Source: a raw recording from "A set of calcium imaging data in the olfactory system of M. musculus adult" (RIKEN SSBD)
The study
The authors use in vivo two-photon GCaMP imaging at several levels of the adult mouse olfactory system (sensory neuron cell bodies, their axon terminals in glomeruli, and mitral/tufted cells) to compare activity during nasal airflow and during odors.

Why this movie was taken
It is one of a series of repeated trials at different airflow rates (50, 100, 200 and 300 appear in the listing, probably mL/min) in the same named field, posterior1. This is trial 1 at rate 50. GCaMP (variant not recorded) reports calcium in mitral/tufted cell dendrites in glomeruli. Both panels show the same 509 x 509 µm field, 1.99 µm per pixel. Left: fluorescence, gray. Right: dF/F against the mean of 0-9 s; black no change, red to yellow to white increase, blue to cyan decrease. 104 frames, 0.429 s apart, 0.0 to 44.2 s of a 45 s recording, each a 3-frame running mean. Stimulus times are not recorded; onset near 13 s is only inferred from other trials in the series, and the end is unknown. No motion or bleaching correction; sniffs are not resolved, and fast flicker may be aliasing.

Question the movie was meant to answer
Does calcium in mitral/tufted cell dendrites change during nasal airflow at this rate, and if so, where and when?

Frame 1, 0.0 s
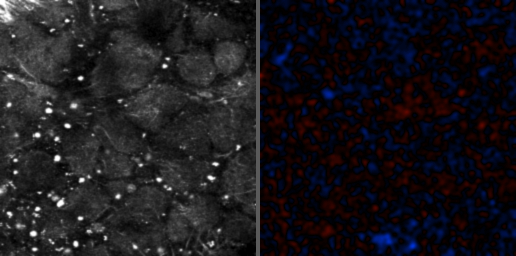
The system is the input layer of the mouse olfactory bulb. Sensory neurons expressing the same odorant receptor send their axons into shared glomeruli, where they release glutamate onto the apical dendritic tufts of mitral and tufted cells; periglomerular and short-axon cells shape that transfer by inhibition. Here the GCaMP-filled tufts form dim, rounded territories about 50-120 µm across, separated by darker seams where juxtaglomerular cells and vessels would lie. Fine processes cross some of them, probably dendrites. The compact bright spots, mostly between the tufts, could be labelled cell bodies or autofluorescent material; the frame cannot decide.

Other work shows that many sensory neurons respond to mechanical pressure as well as odor, so airflow alone can drive glomeruli. The trial asks whether a gentle flow, probably 50 mL/min, does so after synaptic processing, and in which glomeruli.

For now the tufts appear to be at rest: dF/F is a fine mixture of weak rises and falls, with no glomerulus strongly active. One tuft region near the centre sits slightly above its baseline mean and a small patch far from it sits below, probably spontaneous or breathing-linked fluctuation. This frame falls inside the 0-9 s baseline, so values near zero are expected and say nothing yet about airflow.

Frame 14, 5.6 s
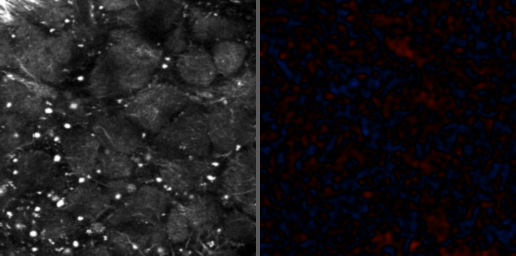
The bulb is spontaneously active before any inferred airflow: single cells and parts of tufts flicker one by one, with no glomerulus-wide wave. The clearest event is cellular. By 1.7 s calcium rises in a thin fibre along one tuft's edge and in a compact body with short branches in a nearby seam. Both stay elevated through about 4.7 s and are back near baseline at 5.6 s. Their shared timing suggests one neuron or two with common input, probably a burst in a tufted-type cell and its dendrite, with slow GCaMP decay prolonging the signal. A slight focus shift could mimic part of the fibre's change, but other fibres do not brighten with it.

Tufts fluctuate more weakly. One lower tuft rises at 4.7 s and has largely faded by 5.6 s, while part of an upper tuft moves from below its mean to slightly above. Intrinsic bursting or breathing-linked input could explain this. Airflow responses must exceed these seconds-long, local swings to be convincing.

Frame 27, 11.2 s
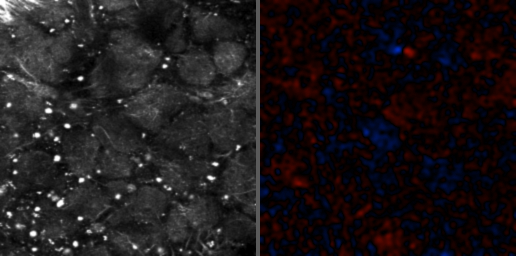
The bulb is still spontaneously active, with individual neurons and glomeruli following their own rhythms. The fibre and the branched cell that rose together earlier now fall together, below their means by 6.4 s, and return close to them by 10.3-11.2 s. This second shared swing strengthens the case for one neuron or common input. A calcium decline after a burst, then renewed firing, would fit; inhibition is possible but not required, because the burst itself raised the baseline mean. For the same reason, at 5.6 s they were probably still falling through that mean, not back at rest.

Beside the fibre, a different process brightens by 8.6 s, the signal spreads into part of its tuft by 10.3 s and has mostly faded at 11.2 s, suggesting a separate local burst. The lower tuft that rose at 4.7 s, right of centre, dips about 8% below its mean as a unit near 7.7-8.2 s and then recovers, so whole tufts can lull spontaneously. Two adjoining central tufts differ weakly in sign across their border by the end. A paired rise and fall at an upper tuft's edge may be slight movement. No field-wide response appears before the inferred onset.

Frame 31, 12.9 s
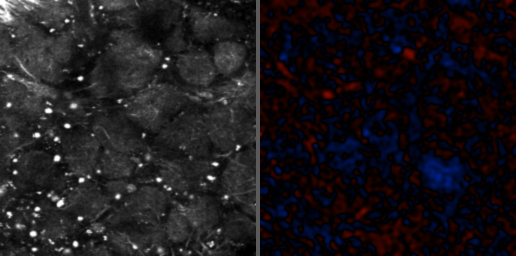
One glomerulus now loses calcium as a unit. The tuft, about 75 µm across and right of centre in the lower half, is close to its mean at 11.6 s, drifts down through 12.4 s and is about 7% below by 12.9 s, filling its territory while most neighbours stay near baseline. That confinement argues against a focus shift and suggests that its mitral/tufted dendrites share reduced sensory drive or increased inhibition, perhaps from periglomerular or short-axon cells; GCaMP cannot separate these.

This is the tuft that rose at 4.7 s and dipped about as deeply near 7.7 s, so another spontaneous lull is the simplest reading. The fall does come close to the inferred onset, and the running mean may mix in later frames, so an early airflow effect is not excluded.

The fibre and seam body are above their means together again, at roughly 8 and 14%. They have now risen, fallen and risen in step, which fits one slowly bursting neuron better than chance. The weak contrast between the two central tufts fades. No glomerulus is clearly excited yet.

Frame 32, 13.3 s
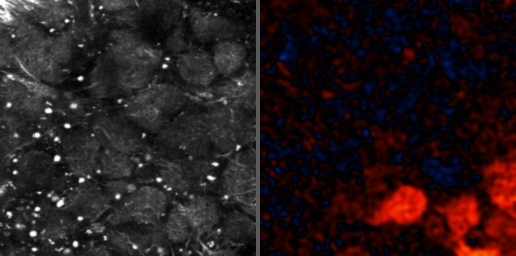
Several glomeruli now switch on together, the first strong excitation in the trial. Calcium rises within one frame in at least four tufts in the lower right part of the field: one at lower centre, one to its right, one at the right edge and one cut off by the bottom edge. The lower-centre tuft also brightens in raw fluorescence. The rise largely fills each territory, suggesting that its mitral/tufted dendrites share excitation from sensory axons, amplified within the glomerulus. Its synchrony at the inferred onset makes airflow the likely cause, though a strong sniff remains possible. The running mean probably blunts the true jump.

Glomeruli in the upper half stay near baseline, but this alone does not show selective drive: the signal grades smoothly from nothing at mid-field to about 15-20% lower down, as expected if the drive begins while the laser is partway through its top-to-bottom scan. The weaker response of lower-left tufts, at the same scan height, is better evidence of real differences in input.

The tuft that dipped just before partly recovers. Its dip preceded its neighbours' visible excitation and did not deepen with it, so lateral inhibition from them is an unlikely cause, although scattered light could mask some inhibition.

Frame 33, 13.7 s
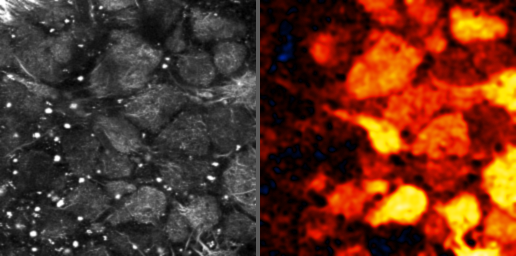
Excitation now extends across much of the sampled bulb within one frame. The large upper-central tuft, the upper-right tuft, a narrow central tuft, a small round upper-left tuft and a fibrous patch at the right edge join the earlier responders, which climb further; several also brighten in raw fluorescence. This breadth fits shared airflow or sniff-locked sensory drive, with a tapering process beside the narrow tuft suggesting that a connected dendrite is active too.

The apparent delay of the upper tufts is probably largely artificial. They join at all lateral positions together, in the order of the scan, as expected if one shared onset caught the previous frame partway down; a short true delay cannot be excluded.

Selectivity is now clear. Two upper-right tufts and one farther down rise only 10-20% beside neighbours at 40-80%, and much of the left side stays near baseline. Sharp borders argue against a focus shift and suggest different receptor input or local inhibition. The tuft that dipped before onset is now positive by about 25%, favouring a passing lull over sustained inhibition. A lower-edge patch, slightly above its mean before onset, falls back to it or just below, perhaps through inhibition or noise.

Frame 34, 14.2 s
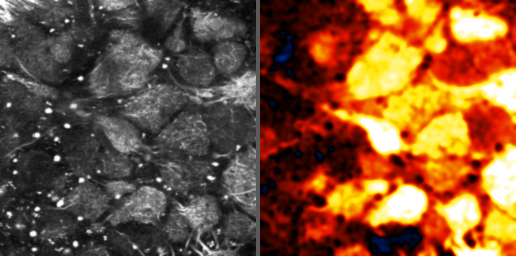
The airflow-like response grows within the glomeruli already recruited, with no clear new group joining. The large upper-central tuft, its two central neighbours and the narrow tuft with its tapering process all climb together and brighten in raw fluorescence. Continued sensory drive and GCaMP's slow rise would explain this, but the three-frame mean also turns a sudden step into a ramp, so the true onset may have been sharper.

The differences between glomeruli persist. The weak right-hand tufts rise only modestly against strongly active neighbours, and some of that could be scattered light. An active process curves along the border of one without its interior matching it, consistent with separate input to each glomerulus.

The dim lower-edge patch stays below baseline and fills in, making noise less likely and local inhibition or reduced input more plausible.

Several compact bright spots remain near zero amid active tissue, favouring autofluorescent material over responding cell bodies, unless they are saturated.

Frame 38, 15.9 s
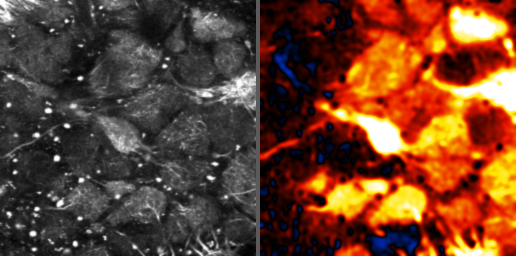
The shared excitation peaks near 14.6 s, then the glomeruli separate by how long they stay active. The large upper-central tuft, its adjoining central tuft and a lower-right tuft have lost well over half of their peak by 15.9 s, and a small round upper-left tuft falls sooner, to about 10% by 15.4 s. The narrow tuft with its tapering process, the right-edge fibrous patch and the upper-right tuft remain strongly active; the lower-centre tuft and the one to its left decline more slowly than the fast group. Since GCaMP can fall this quickly here, the persistent signals probably reflect continuing firing or sensory drive, although display saturation may hide some decline. Adaptation, inhibition or a brief sniff could end the others.

A compact body about 15-18 µm across at the bottom edge does the opposite: it begins to brighten near 15 s and is climbing steeply at 15.9 s while tufts around it fade. Its size fits a juxtaglomerular cell body, probably excited indirectly or filling with calcium slowly, so at least one bright spot is a responding cell.

A long thin process on the left, heading toward the tapering one, brightens by 15.0 s and stays active, perhaps as a connected dendrite or axon. The lower-edge patch remains slightly suppressed.

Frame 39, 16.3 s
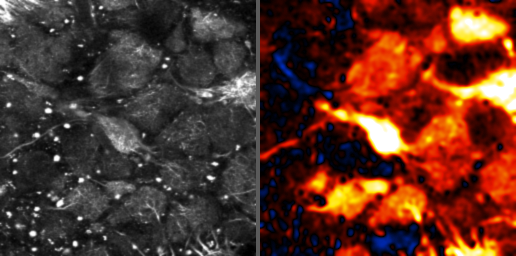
The shared excitation is now collapsing across most glomeruli at once. The large upper-central tuft, its central neighbours, the right-edge tuft and the lower-right tuft all lose much of their signal within one frame, the last nearly reaching baseline. Such synchrony suggests that common sensory drive is ebbing, as after a brief sniff or an adapting response to flow, though shared inhibition could contribute.

The narrow tuft with its tapering process, the right-edge fibrous patch and the upper-right tuft remain strongly active, so their dendrites probably still receive input or keep firing. The lower-centre tuft fades too, but a branched process within it stays brighter; this may be a principal dendrite still firing, or a thick one clearing calcium slowly. The late cell body at the bottom edge keeps rising, past a doubling of its fluorescence.

The tuft below and beside the narrow one slips slightly under baseline. The fibre and seam body at upper left are sinking together, the fibre since about 14.6 s and the body since 15.4 s, to roughly 13% and 12% below their means. This is their usual shared fall after a shared rise, so an intrinsic rhythm could explain it without inhibition by the airflow response.

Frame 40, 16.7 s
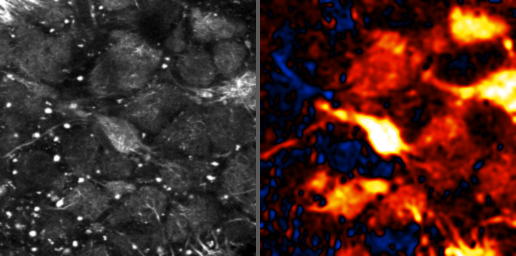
The shared excitation keeps ebbing, and the glomeruli now differ more clearly in how they recover. The lower-right tuft is essentially at baseline, while the right-edge, lower-centre and central-right tufts fade further without reaching it. This smooth, parallel fall suggests that sensory drive has waned and GCaMP is reporting calcium clearance, though the running mean softens its timing.

The persistent group is starting to follow: the right-edge fibrous patch and the upper-right tuft lose some signal, so their response is probably prolonged rather than steady. The narrow tuft remains strongest, with little visible loss, although saturation may hide some. The branched process in the lower-centre tuft still outlasts its surroundings, so either earlier explanation stands.

The tuft below the narrow one now falls below its mean across much of its territory. Its confinement beside an active glomerulus fits lateral inhibition, but loss of its own resting input would look the same. The lower-edge patch remains low.

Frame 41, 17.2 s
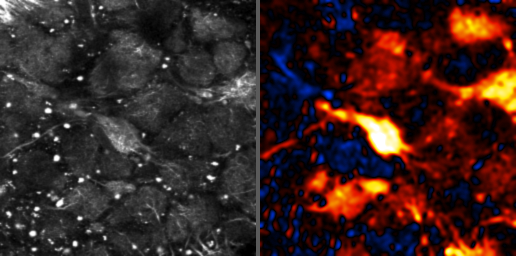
The shared excitation has nearly run its course in the fast glomeruli. The central-right tuft falls to weak scattered points, the central tuft above the narrow one is at baseline with small patches below it, and the large upper-central tuft dims except in its upper part. Residual calcium confined to part of a tuft suggests that some dendrites fire longer or clear calcium more slowly than their neighbours within the same glomerulus.

The narrow tuft now shows its first slight loss, its saturated core thinning in places, while the upper-right tuft and the right-edge patch keep fading. The persistent tufts are therefore probably declining, just later and more slowly. The late cell body at the bottom edge is the exception, still at its high level, so single cells can outlast and lag the tufts around them.

The weak upper-right tuft slips to its mean or just under it beside a still-active process, joining the tuft below the narrow one, which stays about 6% low. Lateral inhibition could explain both, but so could reduced input: in other work, suppressed mitral/tufted calcium was nearly always matched by less glutamate reaching the same glomerulus (PMC8059884). The dips are small.

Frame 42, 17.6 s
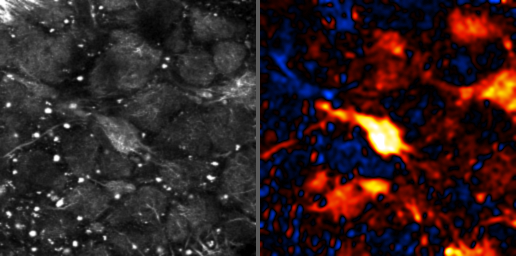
The prolonged responders are now dividing further. The upper-right tuft and the right-edge fibrous patch, with the thin process leading into it, lose calcium clearly, while the narrow tuft thins only slightly. All three were active together, so this difference probably reflects longer sensory drive or continued firing in the narrow tuft's dendrites, although saturation still hides part of its decline.

The large upper-central tuft keeps dimming through its body, leaving its upper patch as the clearest residue. The lower-centre tuft is reduced to its branched process. The tuft to its left fades more slowly, to about 30%, and a small spindle-shaped territory on that tuft's upper border outlasts it at roughly 75%.

The weak upper-right tuft dips over a larger area. Low patches also appear in the central tuft above the narrow one, which had been strongly excited, but its average stays within 2% of its mean, inside its resting swings, so an undershoot is only suggested. At upper left, a band of fibres beside the seam, briefly excited at the peak, now sinks below its mean beside the low fibre of the paired cell.

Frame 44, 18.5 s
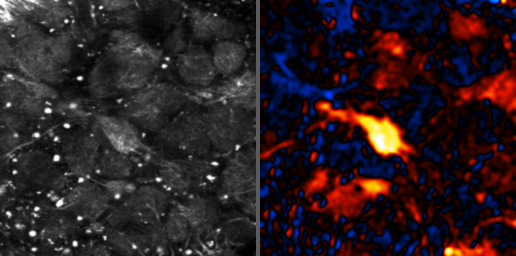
The last strong tufts are now losing calcium too, so their response is a long transient rather than a plateau. The right-edge fibrous patch falls furthest, with its thin connecting process nearly fading out, and the upper-right tuft dims steadily beside it. The narrow tuft finally shows a clear decline as its saturated core shrinks toward one end, though it remains far above the other tufts. Its dendrites probably still receive input or keep firing, since calcium elsewhere cleared within about two seconds. Only the late cell body at the bottom edge holds its level, so its firing or calcium handling differs from that of the tufts.

In the central tuft above the narrow one, scattered low patches join, but the average is still only 1-2% under its mean. A post-excitatory undershoot, through lingering inhibition or reduced firing, is possible but not yet distinguishable from its resting fluctuation.

The tuft below the narrow one becomes slightly less negative while its neighbour is still strongly active. If inhibition from that neighbour caused the dip, it is not tracking calcium there closely; recovering resting input would also fit.

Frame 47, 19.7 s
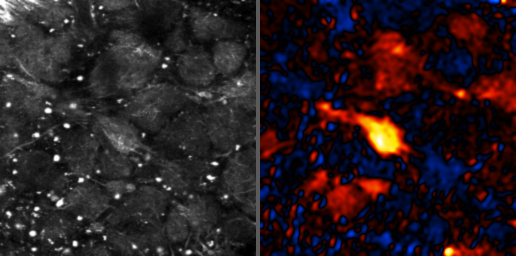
The bulb is no longer simply running down: one glomerulus is weakly re-excited while another falls silent. In the large upper-central tuft, calcium rises again through the body from about 18.9 to 19.7 s. At the same time a compact spot beside the right-edge patch brightens, joined to the tuft by a faint, thin process. That geometry suggests a tufted-type cell and its dendrite bursting with the glomerulus, though the spot could be a dendritic swelling. Local recurrent activity or a small new sensory input could drive it.

Right of centre in the lower half, in the tuft that dipped before onset, calcium falls below baseline by 18.9 s and the dip deepens to about 8% through 19.7 s. It reached the same depth twice before onset, which favours a recurring lull, though inhibition remains possible.

The narrow tuft declines only slowly, and the spindle-shaped territory fades further. The central tuft above the narrow one stays at or just under its mean, without a clear undershoot. The fibre and seam body at upper left climb back part of the way together, the next shared upswing of that probable single neuron.

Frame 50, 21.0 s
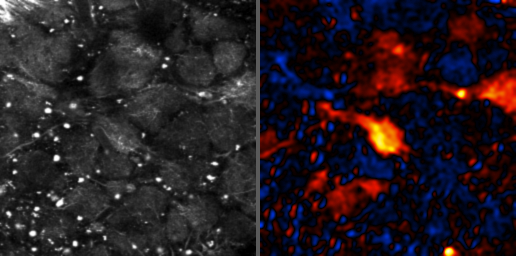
The right-edge glomerulus is now re-excited: its fibrous patch climbs again from 20.2 s, roughly doubling to 30% after its earlier steep decline. The nearby compact spot brightens with it, and the thin process from the spot toward the large upper-central tuft becomes more continuous. Since the upper-central tuft itself only holds or fades slightly, the spot now tracks the right-edge patch better than the tuft I had paired it with. A tufted-type cell sharing the patch's input would fit, but its home glomerulus is unresolved. A sniff or local recurrent firing could supply the drive, as could continuing airflow, since repeat trials show the patch still 20-28% active at this stage. Most glomeruli do not rise with it.

The weak upper-right tuft meanwhile settles about 7-8% below its mean across its whole territory. Deepening as its neighbour recovers fits lateral inhibition, although the dip began earlier and reduced input remains possible. The zone directly beneath the narrow tuft, excited at the peak, also stays about 8% low, whereas the tuft beside it has returned to its mean.

The narrow tuft keeps declining slowly. The recurrent lull right of centre is easing slightly, whereas the fibre and seam body at upper left fall again together, ending their brief recovery.

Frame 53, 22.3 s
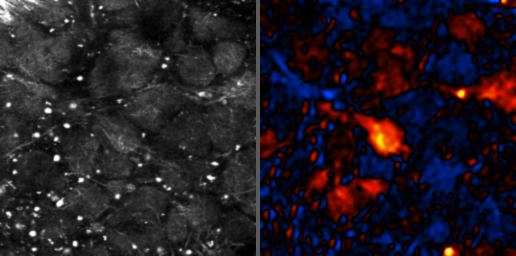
The right-edge glomerulus's second excitation is weakening but not over. Its fibrous patch dims from 21.5 s to about 20%, and the upper-central tuft and the thin process toward it fade too. The compact spot stays bright, so its earlier match to the patch was only partial; a cell body firing on or clearing calcium slowly would fit. The late cell body at the bottom edge also remains high. The narrow tuft keeps shrinking its bright core, and the long process leading in from the left largely fades, consistent with weakening activity in both.

Other glomeruli do not follow in step. The tuft left of the lower-centre one, with its spindle-shaped border, holds near 15% while the spindle begins to climb again at 22.3 s, and the upper-right tuft is steady near 10%, suggesting separate local inputs. The tuft right of centre in the lower half becomes more negative again, by about 11%, so its lull had not ended. The central tuft above the narrow one now dips about 5% below its mean, beyond its resting range, so a late undershoot is plausible there. Renewed inhibition, reduced input or slight bleaching could each produce it.

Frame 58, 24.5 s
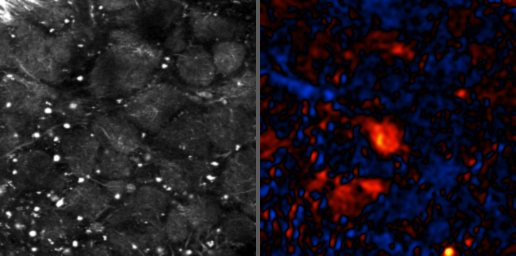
The right-edge glomerulus's second excitation now switches off, along with several upper glomeruli. Its fibrous patch holds near 20% through about 23.2 s, then drops to baseline by 24.5 s. The upper-right and upper-central tufts, which had briefly re-brightened at 23.2 s, fade in the same window. Such a shared step suggests that common drive has stopped. The end of airflow is the likely cause, though unrecorded: in repeats at this rate and in a trial at higher flow, whose sustained responses last until now, the patch falls at the same time. The compact spot falls with the patch but slightly outlasts it, fitting a cell with common input.

The weak upper-right tuft is still about 6% below its mean, and the zone beneath the narrow tuft recovers only slightly, so neither shows prompt relief as activity around them falls.

The narrow tuft's tapering process largely fades while its core persists. The spindle-shaped territory peaks near 23.2 s and then eases. The tuft beside it, left of the lower-centre one, instead strengthens slightly after 23.6 s, so some local drive continues there. A low strip at upper left now follows the band of fibres beside the seam, while the paired fibre itself is starting to recover.

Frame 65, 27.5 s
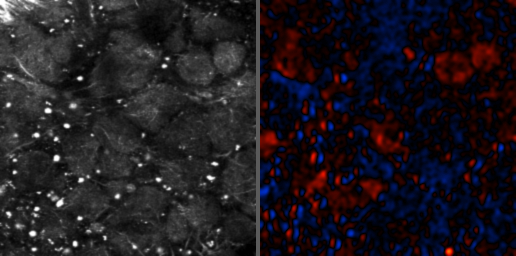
The longest tuft response is now ending: the narrow tuft loses most of its excess calcium, falling fastest before about 25.3 s and more slowly after, from 37% to about 10%, until little but a short rod along one side remains, perhaps a dendrite clearing calcium more slowly. Its excitation lasted over ten seconds and faded gradually, so adaptation fits the long decline, while this last fall closely follows the probable end of airflow. The late cell body at the bottom edge drops to less than half of its plateau in the same window. The tuft left of the lower-centre one, its spindle-shaped border and the upper-central patch also weaken.

Other glomeruli start weakly as these stop. Two adjoining round tufts at upper right rise in sequence, the outer one from about 25 s and its neighbour clearly by 27.0-27.5 s, after having been about 8% below its mean. Release from inhibition or returning input after the flow could drive this rebound; a new sniff is also possible. An upper-left tuft brightens too.

The upper-left fibre and seam body rise above their means together, while the fibre band beside them is still low. They are therefore separate structures with different time courses. The tuft right of centre stays low.

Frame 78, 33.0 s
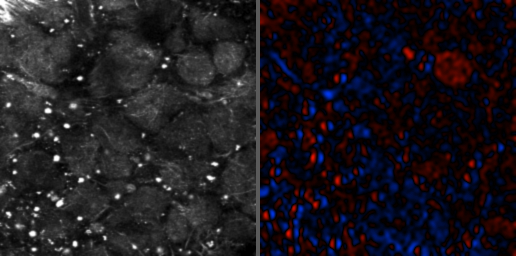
Most glomeruli now return to rest after a last, weaker shared rise. Around 28.3 s the upper-left tuft, both round upper-right tufts and right-edge tissue strengthen together by about 10%, then most fade by about 30 s. Common input, perhaps a sniff, could explain the brief shared part. The inner round tuft stays 5-9% above its mean through 33.0 s as its partner fades. The same tuft shows this lasting rebound at this stage of the repeat trials, so it is probably an after-effect of the stimulus, through relief from inhibition or a slow recovery of input. Off responses are known in juxtaglomerular cells (PMC3578271), but this one is slower. The narrow tuft's residue disappears and the lower patches fade by about 31-32 s. The tuft right of centre rises slightly above baseline, ending its lull.

The upper-left fibre and seam body peak together near 28 s, fall below their means by 30.0 s, stay lowest around 31.3-32.2 s and begin recovering. Another shared cycle supports one slowly bursting neuron, with a dendrite on either side of its body. Paired edges on bright spots reveal a displacement of about 1 µm, but it changes little during this cycle. The lower-edge patch is about 8-9% low near 31 s although its neighbours are quiet.

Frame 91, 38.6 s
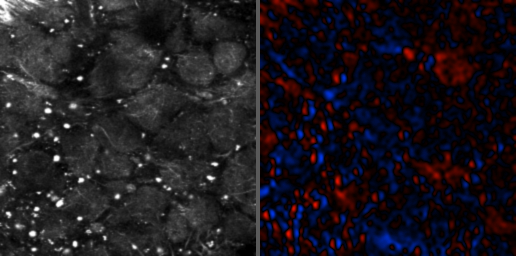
Two neighbouring lower glomeruli now burst briefly without the rest of the field, so activity has returned to the local events seen before airflow. By 36.9 s the lower-centre tuft and the tuft right of centre rise across their territories, and both strengthen to 37.8 s, by little more than 10%. By 38.6 s the first is near baseline and the second keeps a branched residue, perhaps dendrites clearing calcium more slowly. Shared sniff input or spontaneous local firing could drive them. The lower-centre tuft's reversal from weakly low makes bleaching a poor sole explanation for its earlier dip.

As they rise, the lower-edge patch, probably the one suppressed after onset, deepens from about 6 to 9% below its mean and stays low after the burst. This pairing would fit lateral inhibition, but the patch was almost as low near 31 s with its neighbours quiet, so its own fluctuating input is at least as likely.

The fibre and seam body partly recover by 34.8 s, then dip together again, continuing their shared rhythm. The inner round tuft stays active throughout, so its drive is independent of the burst.

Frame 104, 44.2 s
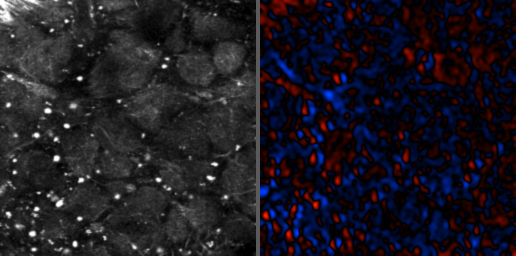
The bulb ends the trial in weak, local activity, with no return of the shared response. The branched residue right of centre is gone by 39.5 s. A lower-left tuft with a brighter focus, probably the one left of lower centre, outlasts it but fades by about 41 s, and the lower-edge patch becomes less negative. A round left-central tuft, probably the one that dipped below the narrow tuft after onset, rises weakly and is clearest at 42.5-43.3 s, while the central tuft beside it, probably the narrow one, stays slightly low. Separate inputs or local inhibition could explain the contrast.

The fibre and seam body nearly recover at 39.5 s, then dip again by 41.2 s, when the low signal joins them and extends into a branch beyond the body. This continuity favours one neuron firing less than at baseline. The inner round tuft finally weakens by 44.2 s.

Overall, the movie shows a broad, selective excitation starting near 13.3 s and fading over about 3 to 13 s. Repeat trials at this rate begin within one frame of the same time and excite nearly the same glomeruli. A chance strong sniff is therefore an unlikely cause and airflow a likely one, although its timing was not recorded and the air could also trigger a sniff or carry odor.

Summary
Sensory axons carrying one receptor type excite mitral/tufted dendrites within a shared glomerulus, while local interneurons inhibit them; GCaMP reports the resulting calcium. Until about 13 s, activity was local: single processes, cell bodies and parts of tufts fluctuated separately, and one tuft dipped as a unit near 7.7 and 12.9 s. From 13.3 to 13.7 s many glomeruli were excited together, peaking near 14.6 s. The apparent order from lower to upper glomeruli follows the scan and is probably mostly artificial. Much of the left side responded weakly.

The glomeruli then recovered differently. Several cleared by 16-17 s, whereas the narrow central tuft stayed active until about 26 s, and a cell body at the bottom edge rose only from 15 s and held until about 25 s. The right-edge glomerulus declined, rose again from 20.2 s and switched off between 23.6 and 24.5 s. A weakly excited upper-right tuft sank about 8% below its mean, then rebounded above it from 27 s. A weaker shared rise came near 28.3 s, and two lower glomeruli burst around 37-38 s. By 44.2 s only weak, local changes remained.

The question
Calcium in mitral/tufted dendrites clearly changes: strong excitation begins at 13.3 s, is widespread at 13.7 s and peaks near 14.6 s. It is strongest in central, upper, right-edge and lower glomeruli. The 0.0 s frame shows the resting contrast; 17.2 and 22.3 s show fast clearance in some tufts and persistence in others. Sharp glomerular borders, brighter raw fluorescence and a drift of only about 1 µm argue against movement as the cause. The three other trials at this rate begin within one frame of the same time and give nearly the same map (correlation 0.94-0.97 with this one), so the response is reliable and a chance sniff is unlikely. In one trial at rate 200 many of the same glomeruli stay active until about 24 s, then fall as the right-edge patch does here. This suggests flow from about 13 to 24 s, with a mostly adapting response at rate 50 and a sustained one at higher flow. Stimulus and sniff times are still missing, and air might act by pressure, by trace odor or by changing sniffing, so the mechanism is not shown.

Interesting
1. Response duration differs between glomeruli, from about 3 to 13 s, and the narrow tuft lasts 12-13 s in every trial at this rate. Receptor adaptation or local recurrent firing could set it. In other work, slow differences in mitral/tufted calcium mostly followed the glutamate input (PMC8059884). Imaging sensory axons and mitral/tufted dendrites together would separate them.

2. The upper-left fibre and seam body rise and fall together through the whole trial, peaking near 3-4, 12-14, 20, 28, 34 and 39.5 s, and in the repeats too. One slowly bursting neuron, probably tufted-type, is likely; cycles before onset mean that airflow need not cause them. The low strip beside the seam from about 17 to 26 s includes a separate band of fibres, briefly excited and then low in every trial examined. Sparse labelling would test this.

3. The inner upper-right tuft goes from low during the probable flow to 7-13% above its mean afterward in all trials examined, a repeatable rebound. Relief from inhibition or recovering input could cause it; varying the flow duration would test the link. The lower-edge patch is weaker evidence for lateral inhibition: it was also low at 0.0 s and near 31 s with quiet neighbours, and was not clearly low at higher flow.

